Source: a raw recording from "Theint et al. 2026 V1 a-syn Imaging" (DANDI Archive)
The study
Thy1-jRGECO1a mice were injected in primary visual cortex (V1) with alpha-synuclein pre-formed fibrils, which seed aggregates like those of Lewy body dementias, or with a control solution, then imaged awake through a cranial window over the following months.

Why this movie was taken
It is one of many recordings, of spontaneous activity (black screen) or of grating viewing, made to compare neuronal activity between groups. This one is a grating session 3 months after injection; the file does not say which injection the mouse got. The mouse is awake and head-fixed; upper layers of V1 are imaged. jRGECO1a, a red calcium indicator shown in gray, brightens in neurons and their processes when they fire; it does not report aggregates. Left: fluorescence. Right: rise above baseline (dF/F against each pixel's 30th percentile in this clip; black 0%, white +89%) in the same field; faint flickering grain is photon noise. Pixels 1.1 µm. By protocol, gratings in one of 8 directions were shown to the opposite eye for 1 s, with 3 s of gray screen between; onset times and directions are not in the file. The clip is a 59.6 s excerpt: 150 frames, 0.4 s apart, each averaging 4 raw frames (10 Hz), so fast events are blurred. Frames were rigidly aligned; motion in depth remains, and bleaching is uncorrected. Contrast is fixed within this movie.

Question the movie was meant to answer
Which cells change in fluorescence while gratings are being shown, when, and how strongly?

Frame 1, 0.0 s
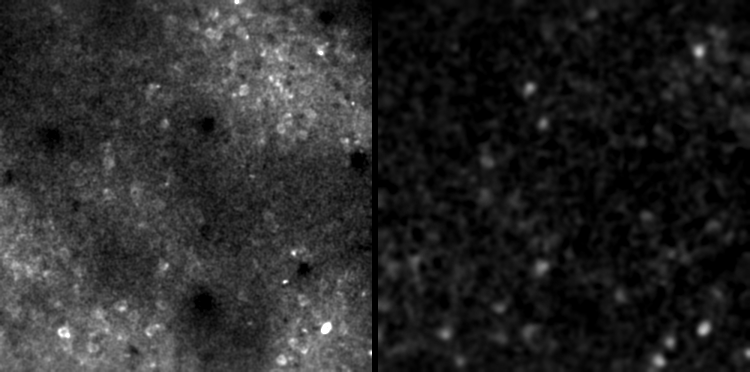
This is the upper-layer network of primary visual cortex in an awake mouse. Thy1 drives jRGECO1a mainly in excitatory pyramidal neurons, whose cell bodies appear here as small rings because the indicator carries a nuclear export signal. The haze between them is neuropil, the mesh of dendrites and axons. The round dark gaps are probably blood vessels, which lack indicator and also absorb light, and vessels nearer the surface may explain the broad dim zones.

When a pyramidal neuron fires, calcium enters through voltage-gated channels and the indicator brightens within tens of milliseconds. In Thy1-jRGECO1a mice the signal then halves in only about 0.11-0.18 s (PMC6181368), so brightness lasting several frames implies continued spiking. In mouse V1, each neuron usually prefers certain grating directions, and running or arousal changes its gain. The experiment asks whether seeded alpha-synuclein pathology alters this activity; this mouse's group is unknown.

At the start, firing is sparse: about a dozen scattered cell bodies stand above baseline, while the neuropil is near baseline, arguing against a population-wide volley. The brightest cell, toward the lower right, is also clearly elevated, whereas several compact bright spots show little rise, so raw brightness alone does not mean activity. Whether a grating is on cannot be told.

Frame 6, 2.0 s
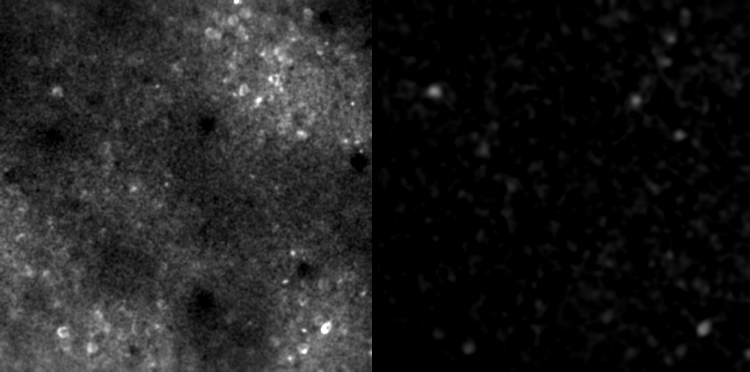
Firing stays sparse and passes from one scattered set of pyramidal neurons to another, with no sign of the population rising together. Most of the cells elevated at the start fade within 0.4 s. A neuron in the left-middle field then brightens at 0.4 s, strengthens at 0.8 s and is nearly back to baseline by 1.2 s, while two neighbours low in the field rise together at 1.2 s and fade soon after. A cell just left of the lower-central vessel stands out only at 1.6 s. These transients reach about +55 to +75% even though each frame averages 0.4 s, so they probably reflect brief bursts rather than single spikes, with rapid calcium clearance afterwards.

By contrast, an upper-left neuron stays elevated from 1.2 to 2.0 s, suggesting repeated firing. The brightest cell falls after the start and is up again at 2.0 s, so its calcium really fluctuates.

The faint background lift at 1.2 s and drop by 2.0 s could be neuropil activity or motion in depth. Neither identifies a grating onset.

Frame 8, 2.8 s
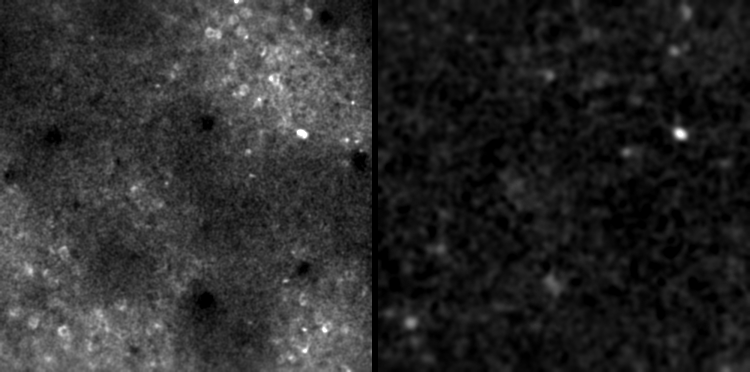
One pyramidal neuron on the right side of the field fires much harder than its neighbours. Its calcium is slightly raised at 2.0 s, a little higher at 2.4 s, and by 2.8 s the cell body reaches the top of the display range (at least +89%). This stepwise build-up in one place suggests spikes arriving faster than calcium is cleared. A preferred grating could drive that, but so could spontaneous input.

Meanwhile the upper-left neuron is back near baseline by 2.4 s, so its firing has paused, and the brightest cell falls as well.

At 2.8 s several other cells show modest rises and the whole field lifts clearly, by about 13% in displayed brightness since 2.4 s, the neuropil included. The fine texture of the field is unchanged and barely shifted, so a change of focus is an unlikely explanation; shared neuropil input or arousal is more plausible, though neither is reported here. These weaker rises are still not secure evidence of a shared visual response.

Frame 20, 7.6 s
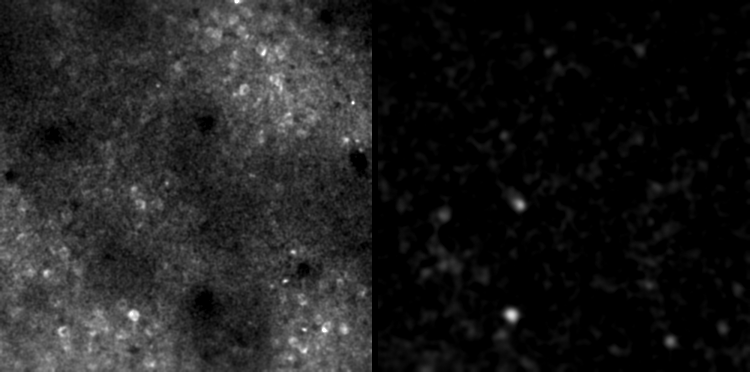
The strongly firing neuron on the right side bursts twice. Its calcium stays at the top of the range from 2.8 to 4.0 s; because the indicator clears within a few tenths of a second, it must have kept spiking for over a second. It falls at 4.4 s, is only slightly raised at 4.8-5.2 s, climbs again at 5.6 s, peaks at 6.0 s and is near baseline by 6.8 s. The two bursts start about 3 s apart, shorter than the 4 s grating cycle, so they cannot both be responses at one fixed delay after grating onset.

Several neighbours are also active, one strongly at 4.0 and 6.0 s, others weakly but repeatedly from 3.6 to 6.8 s, perhaps through shared input. That local group is quiet at 7.6 s.

Firing also appears elsewhere. A site at the lower-left edge rises at 4.0 s. A lower-right neuron rises at 5.2 s, dips, strengthens at 6.0 s and fades; one toward the lower left builds from 6.8 to 7.6 s, when a left-middle cell joins. The neuropil lifts to its highest so far at 6.8 s and drops by 7.6 s. The right-side neuron had already faded by then, so that swing does not explain its fall.

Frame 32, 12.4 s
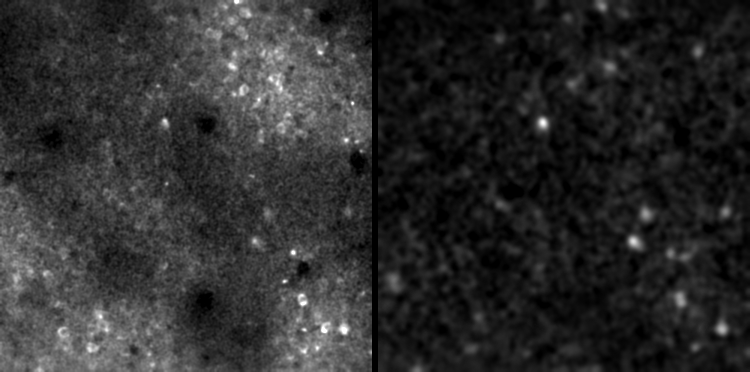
Firing remains sparse and keeps changing hands, but some of the same neurons burst again within seconds. The lower-left and left-middle cells active at 7.6 s are near baseline by 8.0 s, and a few cells on the left edge are briefly up at 8.4 s. The left-middle cell rises again at 9.2 s together with a close neighbour about 40 µm away, which bursts at 9.6 s (+73%), falls, and bursts again at 11.2 s (+80%), when the left-middle cell joins it. Both are quiet by 12.0 s. Two bursts 1.6 s apart cannot both mark grating onsets.

A neuron beside the upper-central vessel also fires twice: raised from 8.8 to 10.0 s, silent from 10.4 to 11.2 s, then up at 11.6 s, saturated at 12.0 s and still high at 12.4 s. Calcium cleared fully between the two spells.

At 12.4 s several neurons right of centre and toward the lower right rise together, while the left side is mostly quiet. They probably share input, perhaps a grating or an arousal change, but timing cannot settle which. The neuropil lifts at 10.0 and 12.4 s and falls at 8.0 and 11.6 s, without any measurable sideways shift at 12.4 s.

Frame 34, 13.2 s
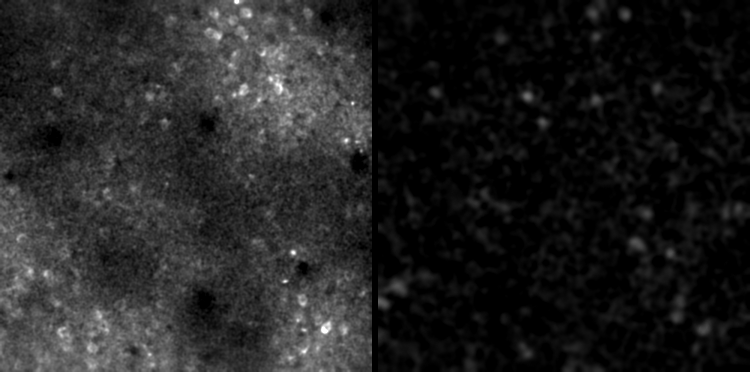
The shared rise at 12.4 s breaks up within 0.4 s as firing passes to other pyramidal neurons. The cell beside the upper-central vessel drops sharply by 12.8 s and is only slightly raised at 13.2 s, so its second spell of spiking has probably ended. A close neighbour brightens at 12.8 s and fades more slowly. In the densely labelled upper-right region, one neuron goes from near baseline at 12.4 s to near the top of the range at 12.8 s, then is only weakly raised by 13.2 s, which suggests a brief burst.

The group right of centre and toward the lower right does not act in step: most of its cells fall by 12.8 s, while one near the lower-right vessel strengthens first. Staggered timing weakens the case for a common trigger, but cannot exclude a grating.

The neuropil drops across the field at 13.2 s by several percent. The fixed bright spots and the fine texture keep their contrast, so a focus change is unlikely, and a drop this small cannot account for cells losing tens of percent; most of these falls are real loss of calcium.

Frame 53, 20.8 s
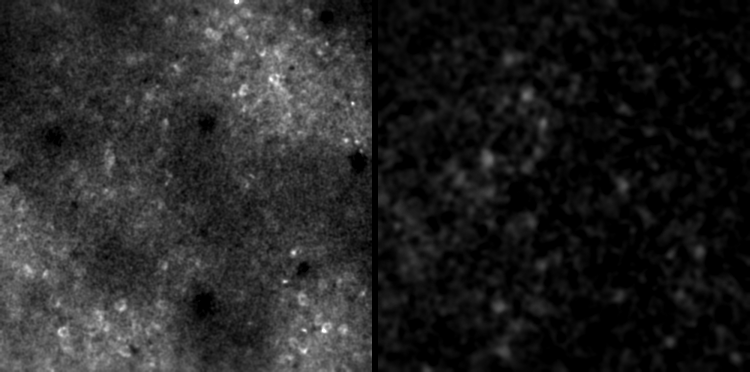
A few neurons fire hard in turn, and some repeat about 4 s later, close to the grating cycle. The clearest is a cell near the lower-central vessel: it bursts at 15.6 s, is silent by 16.4 s, rises from 18.8 s and saturates at 19.6 s. Between those bursts, a separate neuron about 25 µm away saturates at 16.8-17.2 s. A cell left of centre reaches near the top of the range at 14.4 s and rises only weakly at 18.0 s. A left-middle cell is modestly raised at 16.8 and 20.8 s.

In the upper-right region one neuron saturates at 14.0 s and fires again at 16.4 s, 2.4 s later, while another stays strongly raised from 15.2 to 16.0 s, so it kept spiking for about a second.

Grating drive is plausible, and unequal responses could reflect direction tuning. The repeats fall at different phases of the cycle, which could mean different response delays or independent firing; two pairs of bursts cannot establish stimulus locking.

At 19.6 s, about half a dozen scattered neurons are active together, perhaps through shared input. By 20.8 s the strong responders are quiet, while neuropil lifts diffusely on the left.

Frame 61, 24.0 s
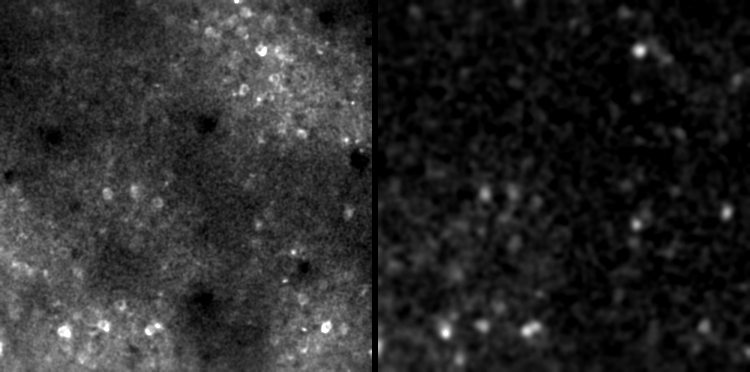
The network goes from brief scattered bursts to its clearest group recruitment of recent seconds. A neuron toward the lower left bursts at 21.2 s and is back near baseline by 22.0 s. At 21.6 s three widely separated neurons, at the top edge, upper left and right of centre, rise by about 65-75%. Weak scattered rises and a diffuse neuropil lift at 22.0 s are mostly gone by 22.4 s.

Three neurons in the upper right then rise at 22.8 s. One of them, the right-side neuron that burst early in the movie, saturates at 23.2 s, is strong until 23.6 s and nearly silent at 24.0 s. At 23.6 s a left-middle pair joins, and a cell beside the lower-central vessel saturates. A thin process extending from this cell also brightens, probably a dendrite filling with calcium as spikes travel back into it. By 24.0 s that cell is falling, an immediate neighbour and two cells farther left are up, and others fire on the right.

This staggered recruitment over about 1.2 s, some 4 s after the 19.6 s group, fits a grating better than the earlier isolated repeats, but arousal or movement could do the same without known onsets.

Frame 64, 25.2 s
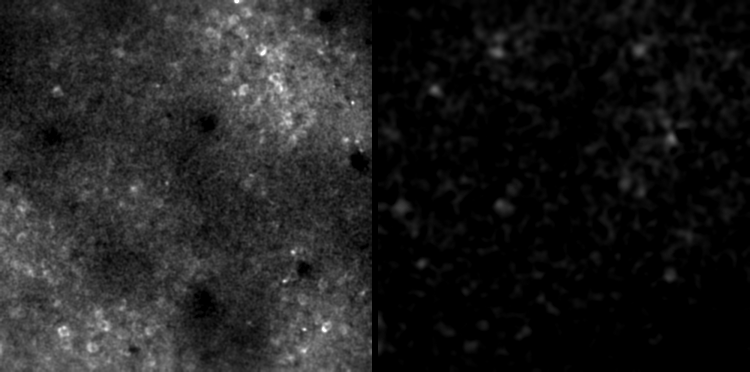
The group recruitment dies away over about a second, with cells dropping out one by one. The upper-right neuron falls first, to a faint rise by 24.4 s, and the right-edge cell also weakens. Beside the lower-central vessel the cell that led at 23.6 s is almost silent by 24.4 s, while its immediate neighbour, recruited later, stays high (+70%). The strong lower-left neuron is also still high then. Both are much weaker by 24.8 s and near baseline by 25.2 s. Since the indicator clears in a few tenths of a second, these different end times mean spiking stopped at different times in each cell.

Recruitment has not quite ended, however. A left-middle neuron and one right of centre rise at 24.4 s. The first is still weakly raised at 25.2 s. At the second site, thin branching structures stand out at 24.8 s and vanish, perhaps active dendrites or processes.

By 25.2 s signal falls broadly, especially in the lower field. The texture of the field stays the same, so this looks more like reduced activity than lost focus, but a grating's end cannot be inferred from it.

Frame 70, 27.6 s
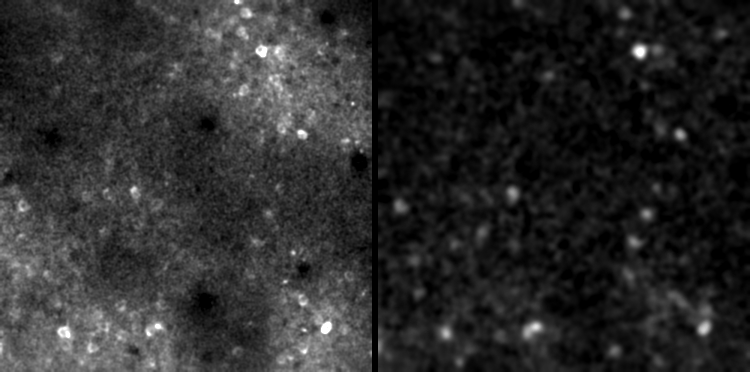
Firing moves in small groups from one part of the network to another, then widens into a new field-wide recruitment by 27.6 s. An upper-left neuron bursts at 25.6 s and is nearly silent by 26.0 s, when several upper-right cells rise briefly. A left-middle cell stays raised until 26.4 s, so some cells were still active after the earlier lull.

At 26.8 s a neuron beside the lower-central vessel is almost alone in firing, at the top of the range; an immediate neighbour joins by 27.2 s, when a cell at the left edge also comes close to it (+81%). The right-side neuron builds from 26.8 s. At 27.6 s an upper-right neuron bursts, and cells across the lower and middle field join, including the bright lower-right one.

Group activity at 19.6, 23.6 and 27.6 s matches the 4 s grating cycle, strengthening the case for visual drive. But onsets are staggered by up to 0.8 s, and the diffuse lift at 27.6 s could reflect arousal, neuropil or depth motion.

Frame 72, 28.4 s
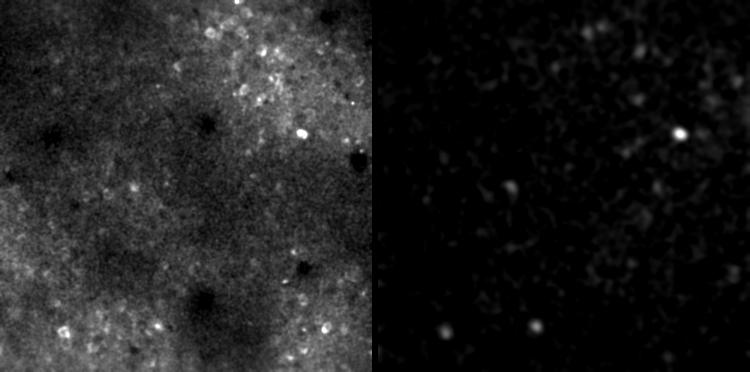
The 27.6 s recruitment hands over to other cells, then mostly collapses within 0.8 s. At 28.0 s the upper-right neuron is still high and the lower-left one climbs to the top of the range, so its spiking probably outlasted the group's onset. The left-edge cell and the immediate neighbour of the lower-central vessel cell have weakened. In the left-middle field, firing shifts from one cell to a close neighbour, which is itself near baseline by 28.4 s.

By 28.4 s the upper-right neuron is only weakly raised and the lower-right one is quiet, while the lower-left and vessel cells are falling, probably as calcium clears. The right-side neuron instead saturates after a weaker rise at 27.2-28.0 s. It brightens while its surroundings dim, so a late burst is likely.

Neuropil drops broadly, most on the left. Fixed bright spots and the fine texture of the field keep their contrast, so the collapse is probably a real fall in activity rather than lost focus, although it still cannot mark a grating's end.

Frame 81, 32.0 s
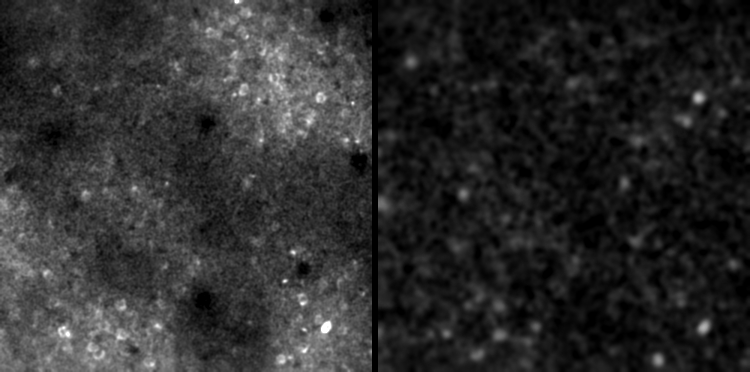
The network drops back to sparse, shifting firing, then recruits more widely again by 32.0 s. The right-side neuron's late burst ends abruptly: it saturates at 28.4 s and is only faintly raised at 28.8 s. It fires again more weakly from 30.0 to 31.6 s, then quiets by 32.0 s as two neighbours rise. At 29.2 s a neuron just left of the lower-central vessel saturates and is still raised at 29.6 s, with weaker rises along the lower-left edge; these are gone by 30.4 s, when activity moves to left-middle, upper-left and upper-right cells.

A neuron near the bottom right, raised since 30.8 s, saturates at 31.6 s, when the cell beside the lower-central vessel is also up. At 32.0 s the bright lower-right neuron, an upper-right cell, and left-middle, upper-left, left-edge and lower-left cells are raised, so not all began together. This wave continues the roughly 4 s rhythm, again favouring gratings, but most rises are modest over a diffuse lift. A smaller lift at 29.2-29.6 s, off that rhythm, shows that neuropil activity, arousal or depth motion can raise the background independently.

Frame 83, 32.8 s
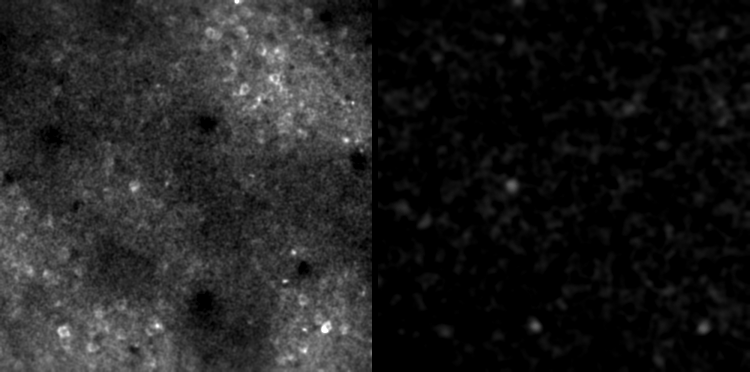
The group recruitment turns over within 0.4 s, then almost vanishes by 32.8 s. The upper-right, right-of-centre and bottom-right cells are weak or quiet by 32.4 s. On the left, firing seems to pass from the active upper-left, left-edge and left-middle cells to neighbours about 20-30 µm away. A lower-left neuron that was barely raised becomes one of the strongest, and another nearby joins. Because the whole field stays in register, these are probably different cells, recruited later. A thin process ending in a small bright spot also appears near the left-middle site, perhaps an active dendrite.

The bright lower-right neuron stays high through 32.4 s and is weaker by 32.8 s, suggesting calcium clearance after spiking. A third left-middle cell then rises, and the cell beside the lower-central vessel regains signal while its surroundings darken, favouring late spiking.

Neuropil drops almost everywhere, probably through reduced input, since the fine texture of the field does not change as it would with a clear shift in depth. The staggered turnover leaves grating onset and end unresolved.

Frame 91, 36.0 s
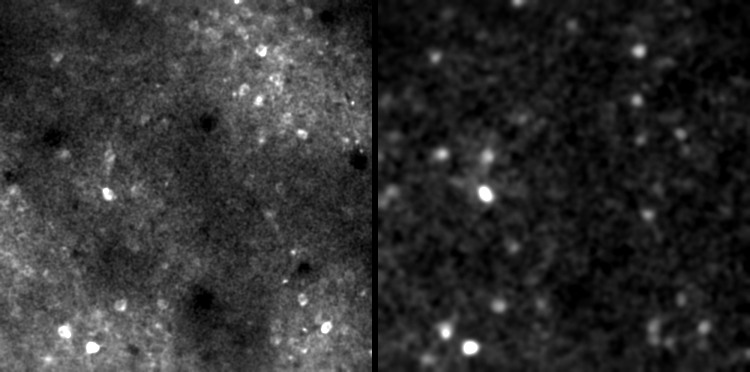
The network recruits its largest group so far after about 2.5 s of sparse firing. From 33.2 to 34.8 s only a few neurons are active at once: an upper-right cluster and a left-side cell at 33.2 s, the cell just left of the lower-central vessel at 33.6 s, a weak left-edge cell at 34.4 s and a lower-left cell at 34.8 s. The right-side neuron, raised at 33.2-34.0 s, saturates at 35.2 s, stays high at 35.6 s and falls by 36.0 s, so its burst precedes the main group.

A left-middle neuron is modestly raised at 35.6 s and saturates at 36.0 s. An elongated site about 40 µm above it brightens too; it was active at 16.8 s without this neuron, so it is probably a separate cell with a process. Two lower-left neurons also become very bright, one about 20 µm from the cell active at 34.8 s. Over a dozen cells across the field are then raised, including the bright lower-right neuron, a modest but repeated participant.

Coming 4 s after the 32.0 s wave, this strengthens the case for grating drive, with different cells dominating each time, perhaps through direction tuning. A neuropil lift accompanies it, so arousal may contribute, but could hardly explain the strongest, cell-specific rises alone.

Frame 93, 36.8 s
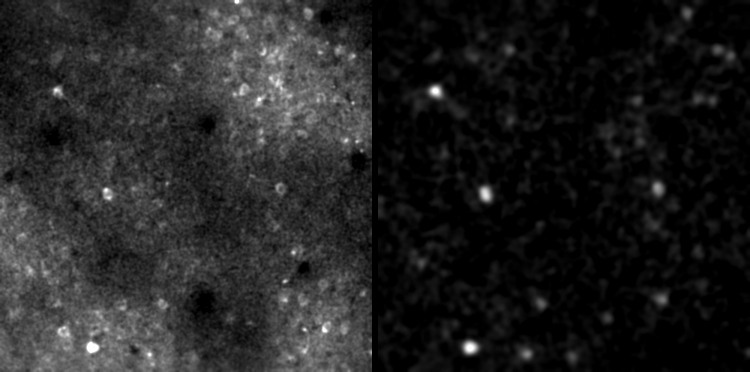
The large group breaks up within 0.4 s, leaving a few strong neurons while others start late. By 36.4 s the right-side neuron and the bright lower-right neuron are near baseline, and one of the two strong lower-left cells has fallen steeply. The other lower-left cell stays saturated through 36.8 s and the left-middle neuron until 36.4 s, dimming at 36.8 s. With an indicator that clears in a few tenths of a second, this means both kept spiking for most of that time.

The elongated site above the left-middle neuron fades while that cell body stays saturated. Thin dendrites clear calcium faster than somata, but a visible gap between the two favours a separate cell. An apical dendrite is unlikely, since apical trunks mostly run in depth, across this imaging plane.

A right-of-centre neuron appears at 36.4 s and holds, and another low in the field rises with it. At 36.8 s an upper-left neuron, about 35-40 µm from the one active earlier, saturates with a thin process, probably a dendrite.

Neuropil drops in two steps, but these new rises come against darkening surroundings. Late responders could still belong to the same grating response.

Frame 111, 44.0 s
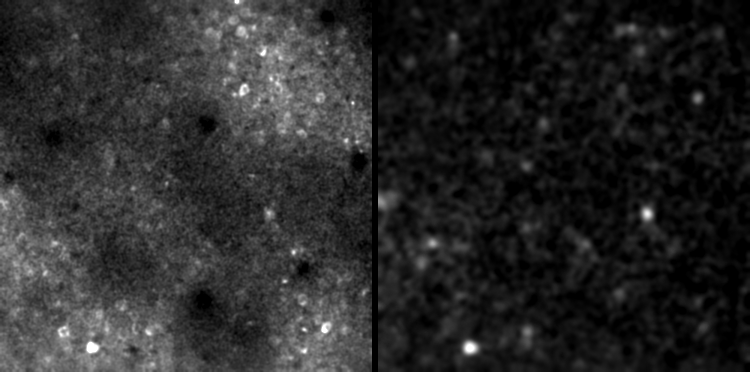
The network thins to near silence by 39.2 s, then recovers piecemeal. The strong lower-left neuron is near baseline by 38.0 s. The upper-left neuron is saturated until 37.2 s and fades by 38.4 s, so it kept spiking for about a second. An upper-right neuron bursts at 37.6 s and the right-side neuron at 38.4 s. At 39.2 s almost no cell is active and the background is lower, probably through reduced input.

Firing returns at 39.6 s with the right-of-centre neuron, several scattered cells and, weakly, a neighbour about 30 µm away. A stronger group follows at 41.2-41.6 s: the lower-left, left-middle and upper-left neurons that dominated at 36.0-37.2 s, with an upper-right cell and the one just left of the lower-central vessel. It fades by 42.4 s, when the cell beside that vessel bursts; the right-side neuron follows at 42.8 s. At 44.0 s the lower-left neuron fires again with the right-of-centre neighbour, over a diffuse neuropil lift.

Activity at 39.6 and 44.0 s fits the 4 s rhythm. The 41.2-41.6 s group falls between, yet the upper-left neuron had fired about 4 s before it and the vessel neighbour about 8 s before it, so it may be a second response time within the same cycle. The lower-left neuron's return only about 2 s later shows that it is not tied to one moment of the cycle.

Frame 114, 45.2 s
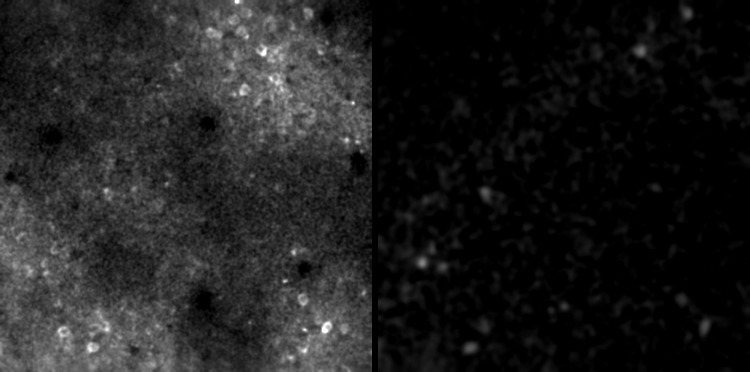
The 44.0 s activity does not grow into a field-wide wave; a few pyramidal neurons fire in turn, and the network is nearly quiet by 45.2 s. The right-of-centre neighbour is only weakly raised by 44.4 s. The lower-left neuron stays at the top of the range to 44.8 s, so it kept spiking. A left-middle neuron jumps from near baseline at 44.4 s to the top of the range at 44.8 s and is weak by 45.2 s, suggesting one brief burst; it is the same cell that fired with the lower-left neuron at 36.0 and 41.2 s, so the two may share input although they lie about 170 µm apart.

At 45.2 s neuropil drops broadly. The lower-left neuron remains visible as a ring and the field's texture is unchanged, favouring real calcium clearance over loss of focus. An upper-right cell, a left-side pair and the bright lower-right neuron are modestly raised against the darker background.

So few participants make 44.0 s weak evidence for the 4 s rhythm, though a grating that few of these cells prefer could look the same.

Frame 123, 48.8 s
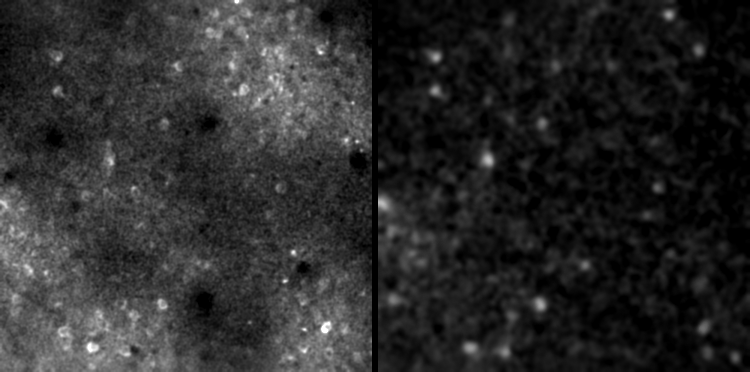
The network falls almost silent, then recruits again in stages over about 1.2 s. An upper-right neuron bursts at 45.6 s beside a weaker neighbour, but by 46.4 s both are quiet and the neuropil has dropped across the field. At 46.8 s the right-side neuron fires strongly, almost alone.

At 47.6 s a left-middle neuron and the one beside the lower-central vessel rise by about 60-70%. The vessel cell is weak by 48.0 s, suggesting a brief burst; its weaker rise at 45.6 s shows it also fires off the 4 s rhythm. The left-middle neuron holds until 48.0 s, when the bright lower-right neuron and another upper-right cell peak.

By 48.8 s these have faded or fallen, and over a dozen others are at least modestly raised, including an upper-left pair, a left-edge cell and a neighbour of the vessel cell. Another left-middle neuron brightens beneath a thin process, probably a dendrite.

Recruitment around 48 s revives the case for grating drive, but changing participants and diffuse neuropil lift leave arousal possible.

